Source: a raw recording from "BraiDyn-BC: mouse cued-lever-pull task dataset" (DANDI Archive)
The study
25 water-restricted, head-fixed mice were trained over 15 sessions to pull a lever with the right forelimb within 1 s of a tone and hold it for water, during wide-field cortical imaging.

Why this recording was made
It is one of many, collected to relate cortex-wide activity to movement and learning; not chosen for its content. Female mouse VG1-GC#109 (VGluT1-Cre::Ai162, 126 days old), awake, day 8; GCaMP6s in excitatory neurons reports population calcium, not single cells. Dorsal cortex through intact skull: olfactory bulbs top, visual cortex bottom, left hemisphere left. Left panel: blue-excited fluorescence, fixed contrast. Right panel: blue minus violet dF/F against each pixel's 25th percentile in the clip, black -6.7% to white +31.3%, brighter = more active; some blood-flow signal remains on vessels. 199 frames, 0-59.4 s, about 0.3 s each (9 raw frames averaged, blurring faster events). Scale not recorded. Tones (0.2 s) at 3.9, 10.8, 18.9, 34.2, 46.0 s (successful pulls) and 25.1 s (pull too short); water at 4.3, 11.8, 19.3, 34.4, 46.2 s. Pull bouts also occur without a tone, e.g. 29.0-30.5, 38.3-40.1, 53.0-53.7 s; licking and body movement were logged.

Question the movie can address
Does cortical activity change around tones, pulls, licks and water, and if so where and when?

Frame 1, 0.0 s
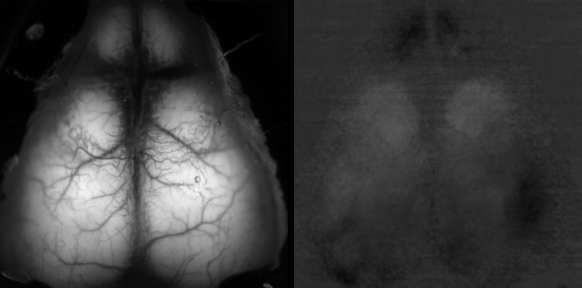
This is the dorsal cortex of an awake mouse, where excitatory neurons carry GCaMP6s. Spiking opens voltage-gated calcium channels, and calcium binding brightens the sensor, so each pixel sums the cell bodies, dendrites and axons of many neurons. From front to back lie the olfactory bulbs, frontal and motor cortex, somatosensory cortex, and retrosplenial and visual areas, with the two hemispheres separated by the midline sinus. Callosal and thalamic connections often make matching areas rise together. In this task, the tone must be turned into a right forelimb pull, which depends mainly on left motor cortex, and then into licking for water, which engages frontal and orofacial areas on both sides. The recording can show whether these steps recruit distinct regions, although GCaMP6s decays over about a second and will blend them.

At present, almost 4 s before the first tone, the cortex is fairly quiet. Frontal-motor cortex on both sides sits about 3-4% above its baseline, while posterior cortex lies near baseline, with a lower patch in the right lateral cortex. A brief lever pull is logged at 0.2 s, within this 0.3 s average, so the frontal activity may be its preparation or first command; posture or readiness remain possible, and one frame cannot tell. The low olfactory bulb signal may partly be residual blood absorption.

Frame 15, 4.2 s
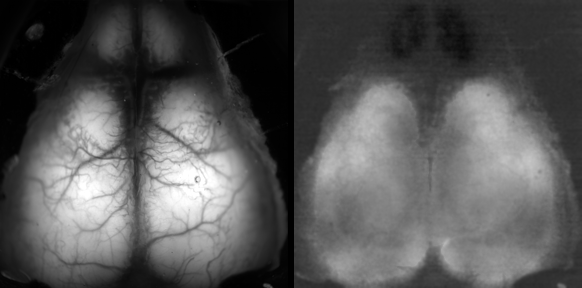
The cue and pull now engage nearly the whole dorsal cortex, with frontal cortex in the lead. At 3.6 s, just before the tone, activity was modest and confined to frontal-motor cortex and a lateral patch, probably whisker-related somatosensory cortex, in each hemisphere. In the frame spanning the tone, from 3.9 s, anterior frontal cortex reaches about 19% while limb-trunk cortex is near 4%; outlines outside the brain suggest that movement has already begun. By 4.2 s, as pulling and licking start, excitatory neurons are elevated from frontal to visual cortex, most strongly in frontal and lateral sensorimotor areas. The rise is bilateral, with no clear left bias despite the right-limb pull. This fits motor preparation and command spreading into movement feedback and arousal, probably through thalamocortical, callosal and neuromodulatory input. Tone, first movement, licks and perhaps the first water at 4.3 s fall too close together to separate here.

Such activation does not require a tone: a weaker bilateral sensorimotor surge at 0.3-0.6 s followed a lever pull logged at 0.2 s and had subsided by 1.5 s. The bulbs stay low while cortex rises, so their signal follows a different process, possibly partly vascular.

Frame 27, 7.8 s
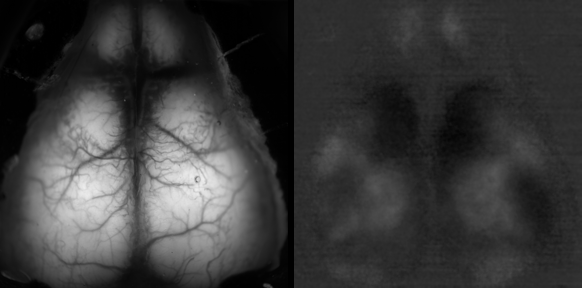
The cortex narrows from a brain-wide response to sustained activity in body-map areas while the mouse keeps working the lever, with pulls logged until 6.9 s and licks at 4.2-4.5 and 5.4-6.5 s. By 4.8 s medial frontal-motor cortex has already dropped well below its surroundings, while lateral sensorimotor strips, probably orofacial, and a paired central patch, probably limb and trunk somatosensory cortex, stay high. Between them and the lateral edge, a probable barrel-cortex region falls early. The active areas weaken by 6.3 s, partly recover around 6.9 s and are weak by 7.8 s, about 0.9 s after the last pull. This outlasts GCaMP6s decay from the first pull alone, so continued pulling, licking and postural movement probably renew the sensory input.

By 7.8 s medial frontal cortex lies below baseline on both sides, suggesting reduced excitatory firing or delayed, incompletely corrected blood absorption. The bulbs rise only by 5.1 s, stay high until about 7.2 s, then fall; sniffing-related input or a vascular lag could explain this. Bright midline streaks at 4.8 s follow vessels and come without outlines outside the brain, so are probably haemodynamic.

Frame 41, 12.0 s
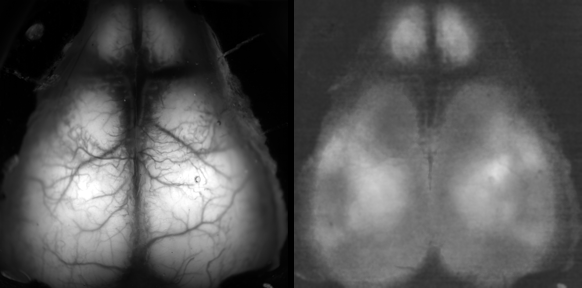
The second successful trial repeats the first trial's sequence, but with a longer gap between cue and pull. Frontal cortex is already rising at 10.5 s and reaches 15-17% in the frame spanning the 10.8 s tone, with lateral cortex close behind, about 0.9 s before the pull bout logged from 11.7 s. Frontal activity therefore leads this pull; anticipation, the tone and licks logged at 11.0-11.3 s may all contribute. By 12.0 s, after pull onset and water at 11.8 s, central limb-trunk and lateral, probably orofacial, areas dominate, medial frontal cortex lags, and posterior cortex has risen too. This fits an early command and arousal signal giving way to sensory feedback. A right-sided focus lies beside a fixed skull blemish, so it is weak evidence for asymmetry.

Before the tone, cortex passed through a global trough at 8.4 s; the frontal dip at 7.8 s now looks like its leading edge. At 9.3 s frontal-motor cortex and the probable barrel patches rose together and then weakened, with no tone, pull or lick logged and little body movement, perhaps with a whisking bout.

The bulbs, low at 11.4 s, are strongly active at 12.0 s, again about a second after the tone. Their abrupt, bulb-wide rise favours sniff-related input over a vascular lag, without excluding blood or motion effects.

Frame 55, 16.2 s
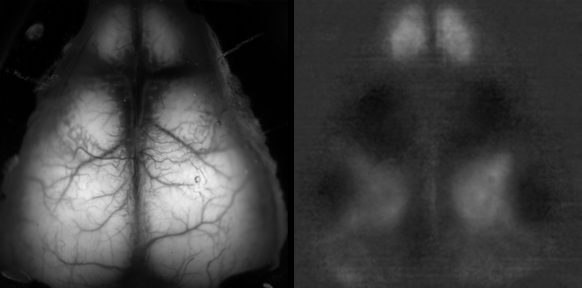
The sensorimotor cortex stays engaged for about 4 s after water, but in waves, matching a pull bout logged until 15.7 s and high body movement. By 12.6 s medial frontal cortex and the probable barrel fields have dropped, while limb-trunk and lateral orofacial areas stay high. A second broad surge peaks around 13.5-14.1 s, then fades. That rebound is too late to be lingering GCaMP6s from the first pull, and it coincides with licks logged at 13.4-14.4 s, so licking with continued pulling is its likely drive. Fixed features outside the brain and the midline vessels also brighten then, so motion or a light change may add to the uniform part of the rise.

At 14.7 s the right limb-trunk patch clearly exceeds the left, about 28% against 20%, well beyond the blemish, and remains stronger at 16.2 s. This better supports a real asymmetry, possibly left-limb or postural feedback. By 16.2 s, half a second after the last pull, frontal and barrel areas lie below baseline, resembling the first trial's aftermath. The bulbs stay high throughout, so their drive is largely separate from these cortical waves.

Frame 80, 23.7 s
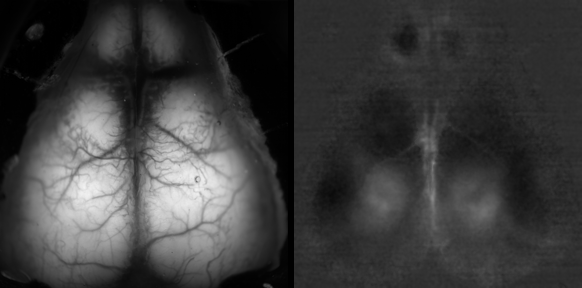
The cortex goes through a broadly similar trough, activation and body-map phase on a third trial, but here the frontal rise comes before the tone and fades. A deep trough across nearly all cortex at 16.8-17.4 s gives way to joint activity in frontal-motor cortex and the probable barrel fields, which peaks at 18.3 s and is weakening when the 18.9 s tone sounds. It therefore reflects whisking or readiness rather than hearing. The frame spanning the tone shows no fresh rise; excitatory activity spreads only from 19.2 s, after pulling starts at 19.1 s with licking. By 19.8 s medial frontal and barrel cortex lag, while lateral orofacial and limb-trunk areas dominate.

Limb-trunk cortex stays high through a pull bout lasting to 21.7 s and climbs to a strong, nearly symmetric peak at 22.5 s, with visual cortex also raised. Continued movement is the likely drive, and the right bias of the second trial is not consistent. By 23.7 s only weak limb-trunk activity remains.

The bulbs are still near baseline at 19.8 s and strong only by 22.5 s, so their lag after the tone is not fixed. Midline vessels fade with cortex by 23.4 s and brighten again at 23.7 s, leaving blood or slight motion possible.

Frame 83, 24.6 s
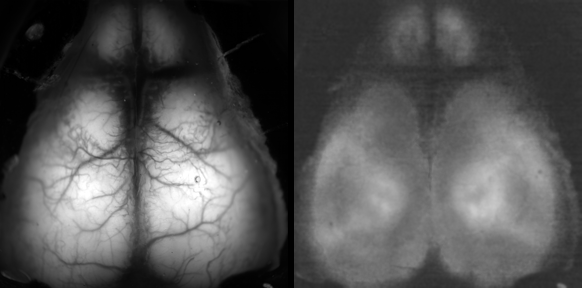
The cortex enters a new brain-wide activation before the 25.1 s tone, so neither that tone nor its short pull can have caused it. Lick contacts logged at 23.8-24.1 s, with strong body movement, are the likely trigger. Limb-trunk cortex, already weakly active, strengthens by 24.0 s as the lateral, probably orofacial, strips switch on. The rise spreads through anterolateral cortex at 24.3 s and reaches medial frontal, left barrel and visual areas by 24.6 s, somewhat stronger in right sensorimotor cortex. This order fits mouth and body movement with its feedback, with arousal probably broadening the response. It also differs from the frontal-barrel pairing that followed earlier troughs, so cortex can leave a low state by more than one route.

The bulbs rise mainly between 24.3 and 24.6 s, showing that they too need no tone or fresh water; sniffing is a plausible drive. Midline vessels brighten at 24.0 s but lose that contrast by 24.6 s. Such a fast reversal, with fixed features outside the brain also showing briefly during the licks, makes slight motion at least as plausible as a blood signal.

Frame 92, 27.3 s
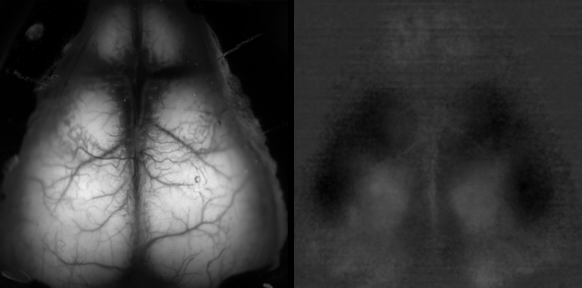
Excitatory activity shifts backward out of frontal cortex although no water follows the short pull. No fresh frontal surge follows the 25.1 s tone; medial frontal and barrel cortex are already lower at 25.2 s, and anterior frontal cortex slips just below baseline by 25.8 s. Limb-trunk and visual areas stay strong to 26.4 s, while the lateral orofacial strips fade sooner. Water is therefore not required for this narrowing. Pulling is logged from 25.1 to 26.2 s but no lick contact after 24.1 s, so limb feedback, with arousal supporting visual cortex, is the plausible drive, and the early loss of orofacial activity fits the absence of licking.

Between 26.4 and 27.0 s, just after pulling stops, limb-trunk, visual and bulb activity collapses together. By 27.3 s a frontal-to-barrel band is below baseline. This shared drop fits an end of movement with a change in sniffing or arousal, although imperfect blood correction may deepen it.

Midline vessels peak after the fixed-feature outlines seen at 25.2 s weaken, which favours residual blood signal over motion here.

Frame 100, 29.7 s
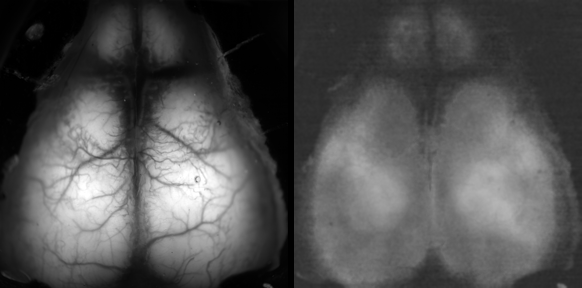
Frontal-motor cortex leads a brain-wide activation around a pull made without a tone. After a brief rebound at 27.6 s, when fixed features outside the brain also show and motion may contribute, limb-trunk cortex goes quiet and most areas reach a trough at 28.5 s, sparing paired medial frontal patches. By 28.8 s these strengthen with the probable barrel fields, more clearly on the left. As the logged pull and licks both start at 29.0 s, this could reflect preparation or motor command, though the same pairing at 9.3 and 18.3 s, without a pull, makes whisking or general readiness equally possible.

By 29.4 s excitatory activity spans the cortex in both hemispheres, and by 29.7 s it favours limb-trunk and lateral orofacial areas while medial frontal cortex lags. Neither tone nor water is therefore needed for this sequence; movement with its feedback and arousal fits better. The bulbs, partly below baseline until 28.8 s, rise clearly only at 29.7 s, again trailing cortex.

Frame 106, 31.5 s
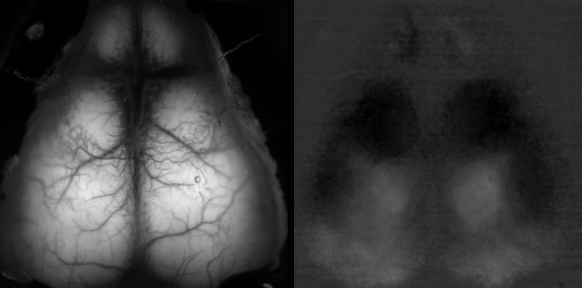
Excitatory activity moves from frontal to body-map and posterior cortex as the untriggered pull continues, then collapses soon after it ends at 30.5 s. Anterior frontal cortex falls first, to about 4% by 30.0-30.3 s, while medial frontal cortex holds near 8% and barrel and orofacial areas decline more slowly. Limb-trunk cortex and posterolateral patches, probably lateral visual or auditory areas, peak around 30.3-30.6 s. This fits sustained limb feedback, with arousal or sound perhaps driving the posterior areas. The bulbs also peak near 30.6 s, possibly with sniffing.

Between 30.9 and 31.2 s cortex and bulbs drop together, as they did near 27 s. By 31.5 s frontal and barrel areas are below baseline, leaving modest limb-trunk and visual activity. Activity ends sooner here than after the first three watered pulls, but so did the pulling: 1.5 s against 2.6-4.0 s, with quiet returning 0.5-1.4 s after the last pull in each case. Length of movement therefore explains the difference without invoking water. The bulbs' loss within about 0.6 s is fast for GCaMP6s, so blood or motion may add to it. Midline streaks flare only at 30.3 s, again leaving motion plausible.

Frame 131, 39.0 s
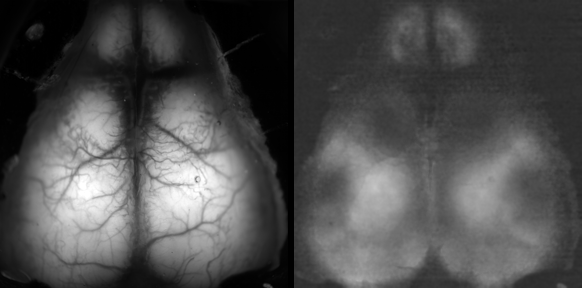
Sensorimotor cortex repeats its body-map pattern around both a rewarded pull and an untriggered one, and its duration follows movement more than water. At 32.4-32.7 s, with no tone or pull but a lick contact logged at 32.2 s, limb-trunk and posterolateral cortex are active amid a brain-wide rise, so a brief mouth or body movement is enough. Cortex is quiet again by 33.3 s; the bulbs, back near baseline then, rise alone by 33.9 s, further separating their drive, plausibly sniffing, from cortical activity. One second after water, at 35.4 s, limb-trunk and lateral orofacial areas dominate and medial frontal cortex lags; by 36.6 s nearly all cortex is low. This rewarded response is short, as are its pulling (34.3-35.0 s) and licking (34.4-34.7 s).

At 37.8 s weak paired medial frontal patches, limb-trunk cortex and right barrel cortex appear together 0.5 s before the next logged pull. Preparation is plausible, but the near-matched frontal patches do not point to a simple right-limb command. By 39.0 s, mid-pull, activity has shifted to limb-trunk, orofacial and visual cortex, with left limb-trunk slightly stronger, consistent with right-limb feedback.

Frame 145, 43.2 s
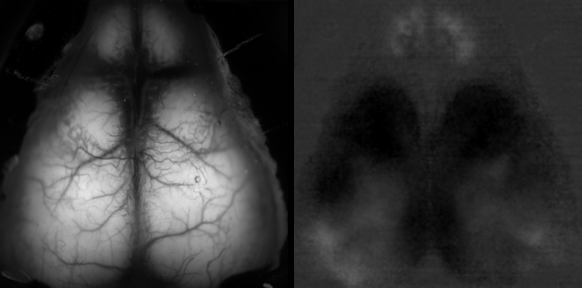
Excitatory activity completes the pull's body-map phase, then runs through another frontal-to-posterior cycle around a second untriggered pull, logged at 41.4-42.3 s with licks at 41.5-41.8 s. Limb-trunk cortex stays near its peak to 39.6 s, late in the first pull and stronger on the left, as right-limb feedback would predict. By 40.5 s, after that pull ends, it has weakened while frontal cortex partly recovers, perhaps in readiness for the next.

At 41.1 s cortex and bulbs are back near baseline, with faint paired frontal and probable barrel patches remaining. As pulling and licking begin, frontal and lateral areas lead a broader rise at 41.7 s, when outlines outside the brain suggest some motion. By 42.3-42.6 s limb-trunk, orofacial and posterolateral areas dominate, slightly right-biased at the end, and the bulbs are strong. Command followed by limb and mouth feedback, with arousal, is the likely basis, without tone or water.

By 43.2 s frontal, barrel and midline posterior cortex lie far below baseline, leaving weak posterolateral activity. Reduced firing is likely, but so fast a drop may include uncorrected blood signal or motion. The bulbs fall a little later than cortex, again partly independent.

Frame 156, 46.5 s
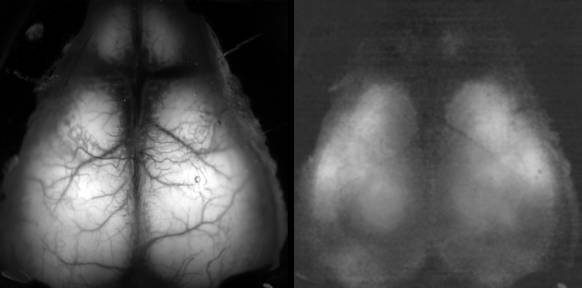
Right barrel cortex probably responds to left-whisker contact or movement before frontal and orofacial cortex switch on for the next rewarded pull. As the trough lifts, the bulbs have fallen by 43.8 s and faint paired frontal patches appear by 44.4 s. At 44.7-45.0 s a strong right lateral focus, about 13-14%, stands well beyond the blemish with almost no left counterpart, alongside frontal activity that is stronger in right medial cortex, perhaps whisker motor cortex. No pull or lick is logged then and body movement is low, so a local whisker event fits better than a general one. It is fading by 45.3 s. This supports the whisker reading of earlier frontal-barrel pairings.

By 45.9 s frontal and lateral sensorimotor areas surge bilaterally while limb-trunk cortex stays low. That frame spans the 46.0 s tone and the first pull at 46.1 s; frontal cortex was already at 4-5% at 45.6 s, so preparation probably began before the tone. Faint outlines outside the brain suggest accompanying motion. By 46.5 s, with pulling and licking under way, limb-trunk cortex has joined, the lateral strips are strongest and medial frontal cortex lags, consistent with limb and mouth feedback. The bulbs remain weak.

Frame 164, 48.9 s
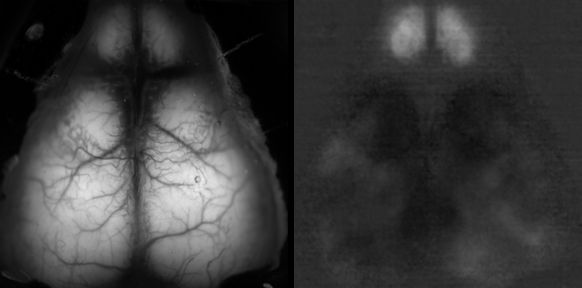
Limb-trunk cortex takes over from frontal cortex after this rewarded pull, then nearly the whole cortex shuts down while the bulbs stay active. By 46.8 s the limb-trunk patch has sharpened and is clearly stronger on the left, as right-forelimb feedback would predict. Medial frontal and probable barrel cortex lag. The lateral strips stay high through 48.0 s, more than a second after the last lick contact logged at 46.8 s, so swallowing or other mouth movement may add to licking feedback. The left bias resembles that at 39.6 s but was absent after some earlier rewarded pulls, so posture or other limbs probably also contribute.

Activity weakens from 47.7 s and collapses between 48.3 and 48.9 s, sooner after water than in the first three trials. Pulling was also brief here, ending at 47.0 s, so less movement is the likely reason. By 48.9 s frontal and midline posterior cortex lie below baseline; the blue-excited fluorescence dims too, so subtraction alone did not create the fall, though blood absorption could deepen it.

The bulbs switch on between 46.8 and 47.4 s and outlast cortex, plausibly through sniffing.

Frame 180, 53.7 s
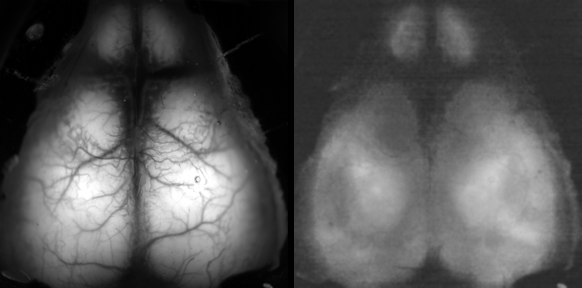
Excitatory neurons swing from one of the deepest troughs yet into two frontal-to-body-map cycles, each around a pull made without tone or water. At 49.8 s frontal and lateral cortex lie far below baseline and the bulbs have gone quiet. Medial frontal and left barrel cortex lift first at 50.1 s, and by 50.4 s, during pulling and licking logged at 50.3-50.7 s, frontal-motor and probable barrel cortex surge bilaterally while limb-trunk and visual areas lag. Motor command is likely, with whisking possible; outlines outside the brain suggest some motion. By 51.0-51.3 s limb-trunk, orofacial and posterolateral areas dominate, fitting sensory feedback, and by 52.2 s most cortex is low again.

At 52.8 s, just before the 53.0 s pull and licks, frontal and limb-trunk activity is only faint, so strong frontal patches do not reliably announce a pull. As it ends at 53.7 s, nearly all cortex is active, with left medial frontal cortex lagging and sensorimotor activity broader on the right. The left bias seen after some pulls is therefore not a consistent signature of the right limb. The bulbs rise again in both cycles, strongest after the frontal phase.

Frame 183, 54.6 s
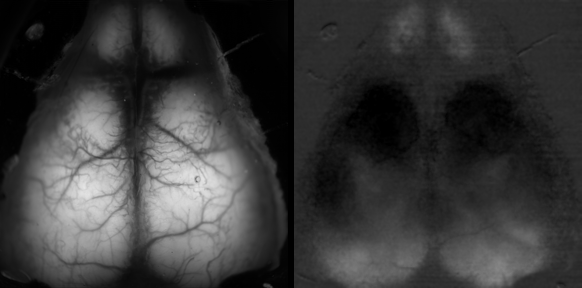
Excitatory activity drains from front to back after the untriggered pull ends at 53.7 s, leaving visual cortex as the main active area. Frontal-motor cortex drops first on both sides by 54.0 s, while limb-trunk cortex and a right posterolateral patch stay high and the bulbs peak. Limb-trunk cortex then fades, and by 54.6 s frontal cortex and the probable barrel field, especially on the left, are far below baseline. Loss of motor drive followed by fading limb feedback would explain this order, with arousal or visual input perhaps sustaining posterior cortex.

The speed resembles the shutdown after the 29.0–30.5 s pull. Because baseline is each pixel's 25th percentile, going below it means less firing than usual, not silence. So deep a fall in under a second is fast for GCaMP6s, and outlines outside the brain at 54.3–54.6 s suggest motion, so blood or motion may exaggerate it. The bulbs also dim sharply by 54.3 s but remain above baseline, so this time they fall largely with cortex.

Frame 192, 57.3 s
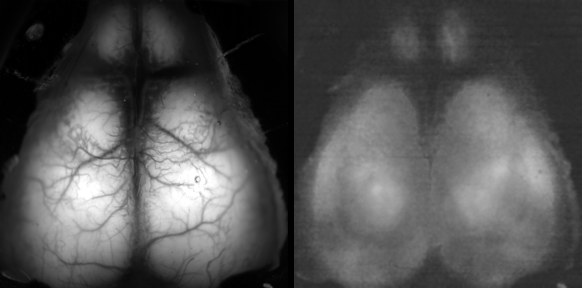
Frontal and probable barrel cortex reactivate while limb-trunk cortex is falling; then nearly the whole cortex switches on as the mouse licks and starts another untriggered pull. By 55.2 s frontal cortex has climbed back to near baseline. Faint paired frontal and barrel patches appear at 55.5 s amid a small general rise, and the right barrel patch is stronger at 55.8 s. By 56.4 s medial frontal activity continues back along the midline, while limb-trunk and much of lateral somatosensory cortex lie well below baseline. Whisking or readiness with little limb movement could explain this split; inhibition of limb-trunk cortex is another possibility.

Frontal cortex strengthens at 56.7 s, frontal and lateral areas surge in both hemispheres by 57.0 s, and by 57.3 s limb-trunk cortex is strongest. Licks are logged at 56.9-57.1 s and pulling from 57.4 s, so frontal activity leads both; preparation, then mouth and limb feedback with arousal, is likely. The blue-excited fluorescence brightens too, so subtraction alone did not create the rise.

The bulbs plunge below baseline by 55.2 s as frontal cortex recovers. They recover only by 57.0 s, perhaps with renewed sniffing.

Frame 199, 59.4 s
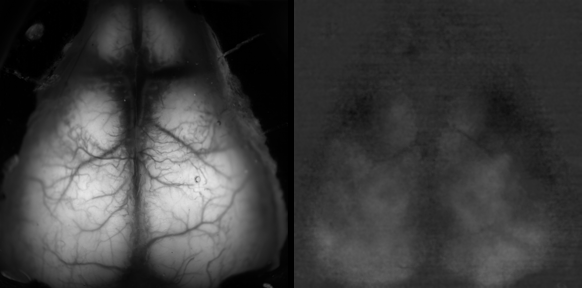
Excitatory neurons build to the strongest brain-wide activation in the recording around a pull logged at 57.4-58.0 s, then shut down from front to back, with no tone or water nearby. Limb-trunk cortex leads at 57.3 s, but by 57.9 s medial frontal-motor cortex surges to about 30% on both sides alongside it and the right lateral strip. So frontal cortex can be re-recruited after limb-trunk activity; the front-to-back order is not strictly one-way. Body movement is high over these last two seconds, so vigorous movement beyond the pull, or stronger arousal, is plausible. Bright midline vessels and outlines outside the brain suggest motion adds to this peak.

By 58.2 s frontal cortex is falling, and by 58.5 s right limb-trunk cortex dominates; by 58.8 s activity favours limb-trunk, posterolateral and visual areas, consistent with fading motor drive and lingering feedback. By 59.4 s frontolateral cortex is slightly below baseline, with weak posterior activity remaining. The blue-excited fluorescence dims too, though blood or motion may steepen the drop.

The bulbs stay high through 58.8 s, then fall with cortex, so their independence is only partial.

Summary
Excitatory neurons across the dorsal cortex work as linked networks: frontal-motor areas help prepare and drive movement, while somatosensory areas receive feedback from limbs, mouth and whiskers. GCaMP6s showed this cortex alternating between troughs and broad, largely bilateral activations, each of which coincided with a logged pull or lick. Around the first rewarded pull, activity rose in frontal cortex at 3.9 s, spread almost everywhere by 4.2 s, then narrowed to limb-trunk and lateral, probably orofacial, areas. Rewarded pulls near 11-12, 19, 34-35 and 46 s gave related patterns, as did pulls without a tone (29.0, 38.3, 41.4, 50.3, 53.0 and 57.4 s) and licks without a pull (23.8 and 32.2 s). Activity subsided 0.5-1.6 s after each pull bout ended, so long responses followed long bouts. Averaged over bouts, anterior frontal cortex peaked about 0.3-0.6 s after pull onset, limb-trunk and visual cortex near 0.9 s, and the bulbs near 1.5 s, but limb-trunk cortex sometimes led (24.0 s), and frontal cortex surged again at 57.9 s. Movement, its feedback and arousal are the likeliest common drivers.

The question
Largely yes for movement. Cortical activity clearly changes around pulls: compare 3.6 with 4.2 s, and the untriggered pull at 28.5, 29.7 and 31.5 s. Frontal and lateral sensorimotor areas usually rise early; limb-trunk and posterior areas dominate later, with no consistent left bias. Overall activity followed logged body movement (r = 0.83 over 2 s bins). Licks also count: the surge at 13.5-14.1 s and the activations at 24 and 32 s match lick contacts, although most other licks overlap pulls. A separate tone response is not shown. Most pulls began within 0.3 s of the tone; before the slower pull at 11.7 s frontal cortex was already rising at 10.5 s, and at 18.9 s no rise came until pulling began. In this mouse's day-4 recording, three missed tones without a prompt lick or pull were followed by small early rises, about 2-6% and mainly posterior, against 7-10% after its two rewarded tones. Water is neither necessary for the later pattern (25.8-26.4 s) nor reliable in prolonging it (36.6 s). Few trials, and possible blood or motion effects, prevent causal conclusions.

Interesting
1. The bulbs stay active while cortex is low (33.9 and 48.9 s), yet fall with it elsewhere (31.2 s), and they trail cortex by roughly 0.3-0.6 s overall. Sniff-related input, with a shared arousal influence, could explain this. I am fairly sure of the partial independence, unsure of the cause. Recording nasal airflow and briefly blocking a nostril would test it.

2. Frontal and probable barrel cortex repeatedly oppose limb-trunk cortex: they are low while it is high at 16.2 and 31.5 s, and the reverse holds at 18.3-18.6 s. These may be whisking and limb-feedback states, or suppression between networks. The medial frontal patches lie roughly where whisker motor cortex is expected, but in other mice whisking activity in barrel cortex depended on thalamus and secondary somatosensory cortex rather than on whisker motor cortex (PMC10860602), so the pair may share a drive. The pattern recurs, so I am fairly confident in it; the mechanism is a guess. Whisker and body video, the violet channel and GFP-control mice would separate behaviour from blood or motion, and local silencing would test suppression.

3. Right lateral, probably barrel, cortex activates with little left counterpart at 44.7-45.0 s, when no pull or lick is logged and body movement is low, perhaps from left-whisker contact. It is one event, so my confidence in the cause is low. Whisker video and controlled deflection, which would also map barrel cortex, would test it.

